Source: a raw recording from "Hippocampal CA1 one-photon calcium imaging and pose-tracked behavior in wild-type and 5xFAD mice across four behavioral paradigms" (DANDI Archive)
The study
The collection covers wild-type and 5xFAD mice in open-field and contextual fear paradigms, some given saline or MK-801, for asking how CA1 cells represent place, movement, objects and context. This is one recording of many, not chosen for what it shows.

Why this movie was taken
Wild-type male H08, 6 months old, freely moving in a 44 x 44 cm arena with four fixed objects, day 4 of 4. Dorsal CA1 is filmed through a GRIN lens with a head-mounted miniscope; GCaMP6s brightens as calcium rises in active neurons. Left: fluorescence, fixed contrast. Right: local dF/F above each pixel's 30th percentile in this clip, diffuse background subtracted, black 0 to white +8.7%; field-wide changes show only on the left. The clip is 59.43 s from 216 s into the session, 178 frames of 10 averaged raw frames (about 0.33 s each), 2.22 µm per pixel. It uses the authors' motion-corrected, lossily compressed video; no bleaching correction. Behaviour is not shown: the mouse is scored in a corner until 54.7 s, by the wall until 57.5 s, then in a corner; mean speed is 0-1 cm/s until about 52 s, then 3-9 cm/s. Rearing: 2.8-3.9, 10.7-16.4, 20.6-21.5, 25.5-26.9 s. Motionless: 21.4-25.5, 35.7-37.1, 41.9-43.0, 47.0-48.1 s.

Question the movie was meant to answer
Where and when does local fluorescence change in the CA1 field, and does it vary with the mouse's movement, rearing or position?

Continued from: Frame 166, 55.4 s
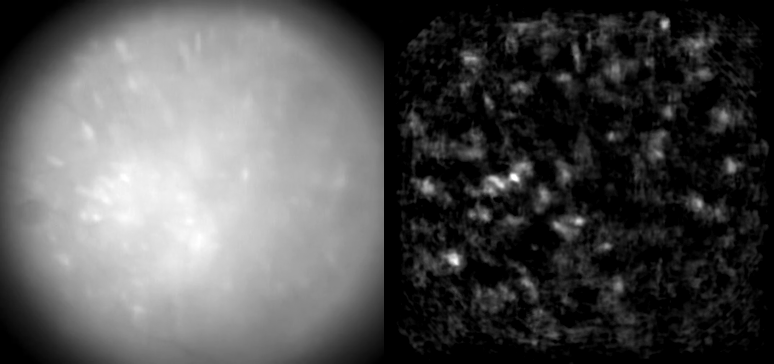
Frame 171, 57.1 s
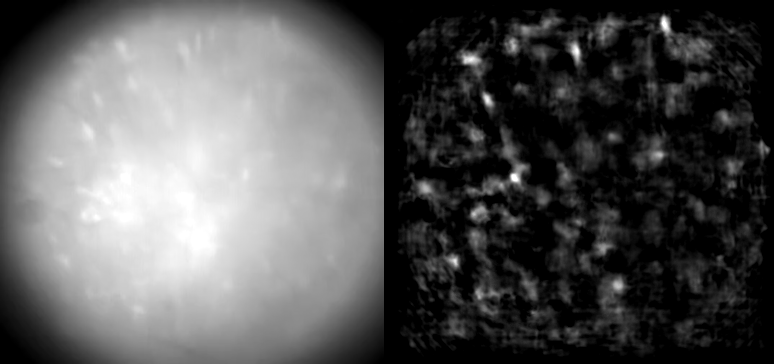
CA1's field-wide brightening, under way since the mouse set off at about 52 s, continues as it moves along the wall: diffuse fluorescence climbs from about 22 to 29% above the resting level by 57.1 s. The rise is similar in proportion across the field; it only looks strongest in and below the initial cluster because that tissue is brightest to begin with. Fixed bright structures gain much less than the haze does, so a brighter lamp is unlikely. Many active cells and neuropil out of focus could produce the haze through locomotion- or arousal-related input, but a focus change could contribute. Blood volume in hippocampus also surges after running [PMC7713412], but more blood would by itself darken the image.

Local activity meanwhile hands over. The probable cluster soma stays visible but stands out less from its surroundings, while the structured patch beside it, the lower-central pair and the source beyond the cluster's lower edge fade. A source between cluster and centre peaks at 55.7 to 56.1 s and then dims, like a short burst. A lower-field source strengthens by 57.1 s.

Several elongated sites near the upper edge brighten together, and a streak extends from the cluster soma by 56.7 s. Shared input or a dendrite is possible, but dark margins beside several upper sites make slight brain or focus motion equally plausible. One wall pass cannot show place tuning.

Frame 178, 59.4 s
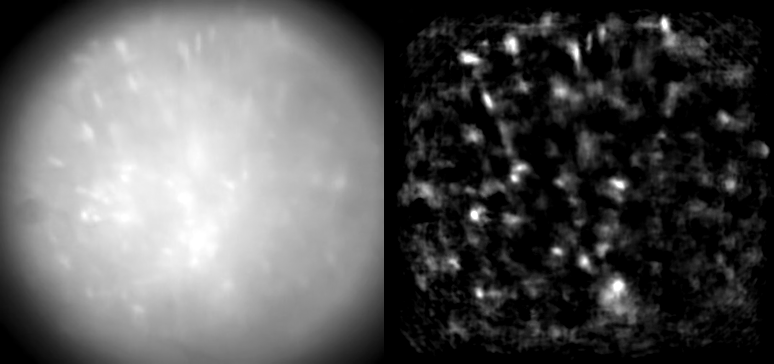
CA1 adds a set of compact, probably somatic sources to its raised background as the mouse leaves the wall for a corner at 57.5 s. The field-wide haze eases only slightly, from about 29 to 25% above the resting level at 58.4 s, and is back at 29% by 59.1 s. It has not begun a lasting return although the mean speed has already fallen from about 9 to 5 cm/s. Local points become clearer against this haze, which fits individual cells firing, though a small focus change could contribute.

The cluster soma flickers without a clear decline, and a partner directly beside it brightens by 58.4 s; both stay visible, favouring two cells. A source nearer the field's edge strengthens from 57.8 s and holds. Between 57.8 and 58.4 s, a central source switches on and a lower-central one intensifies; a neighbour of the latter follows by 59.1 to 59.4 s. The lower-field source strengthens within a broad halo, perhaps neuropil or deeper cells.

The upper-edge sites persist with dark margins, and several had also varied together during rest, so a shared displacement or focus change remains possible there. Corner entry and locomotion overlap, and similar local turnover occurred throughout rest. This clip shows changing ensembles and a field-wide rise with movement, but cannot establish cellular tuning to place, movement or rearing.

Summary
CA1 pyramidal cells fire sparsely. Calcium entering during bursts brightens GCaMP6s, which then fades over seconds as firing stops and calcium clears. In this field the active set kept changing while the mouse stayed in its corner: some sites dimmed in place as others, often close neighbours, switched on. Several probable somata stayed bright for seconds, suggesting repeated firing.

Turnover continued at similar rates through rears, immobility and other rest. Onsets came unevenly: many sites switched on together near 20.1 to 20.5, 31.2 and 39.6 s, with a local lull near 36 to 38 s. Shared input is plausible.

A new local set was active by 51.0 s, before speed rose at about 52 s. As the mouse set off, diffuse fluorescence rose across the whole field: about 10% by 52.0 s, 17% by 53.4 s and 29% by 57.1 s. It eased only to 25% at 58.4 s and was back near 29% at the end. More local sites also joined during movement, with the initial cluster strongest near 54.4 to 55.4 s.

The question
The movie answers this partly. It shows where and when local fluorescence changed: at scattered, mostly compact sites, with a different set at 17.8, 31.6, 49.7 and 59.4 s. It shows a field-wide change with movement, as large as 29%, starting with locomotion and similar in proportion across the field. In another recording of this mouse and in recordings of three other wild-type mice, field brightness also followed speed (correlations 0.50 to 0.76 over two-second intervals), whereas the number of local onsets did not follow speed consistently. Here local onsets were more frequent in movement than at rest, but there was one departure and possible tissue displacement.

Rearing brought no consistent shared local rise. Diffuse fluorescence was 4 to 7% higher in the two seconds after three of the four rears than just before them, and 2% lower after the other; this is suggestive only, and similar drifts occurred without rears. Cells joined during immobility. Position cannot be separated from movement, because there was one wall pass and one corner entry.

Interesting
1. Groups of sites switched on together at rest, most clearly at 31.2 and 39.6 s, where counts matched or exceeded what shuffled timing usually gave, and less clearly at 20.1 to 20.5 s, just before a rear. They could reflect rest-related reactivation. In other mice ripples occurred about 0.18 times a second in quiet immobility [PMC13400744], so these few groups cannot be read as one per ripple. Confidence is moderate for shared timing and low for ripples, since small focus changes could add soft patches. Test: record local field potential with full-rate imaging and extracted cells.

2. The field-wide rise began with locomotion and had not reversed as speed fell. It could be neuropil, interneurons and out-of-focus cells driven by locomotion or arousal. More blood would by itself darken fluorescence [PMC11177117], so blood volume is an unlikely sole cause, and fixed structures gained less than the haze, which argues against a brighter lamp; a focus change is not excluded. Confidence in the rise is high; in a neural cause, low to moderate. Test: many running bouts with a calcium-insensitive reference channel, plus pupil or neuromodulator measurements.

3. Several elongated upper-edge sites were bright at 0 s, faded, and brightened together at 57 to 59.4 s. Four of them also varied together through rest, more than most distant pairs of sites, partly through a shared slow decline. This favours a common cause such as a slow focus drift that reversed when the mouse moved, though shared input is possible. Confidence in re-engagement of the same cells is low. Test: compare their brightness with measured focus and registration shifts across the whole session.

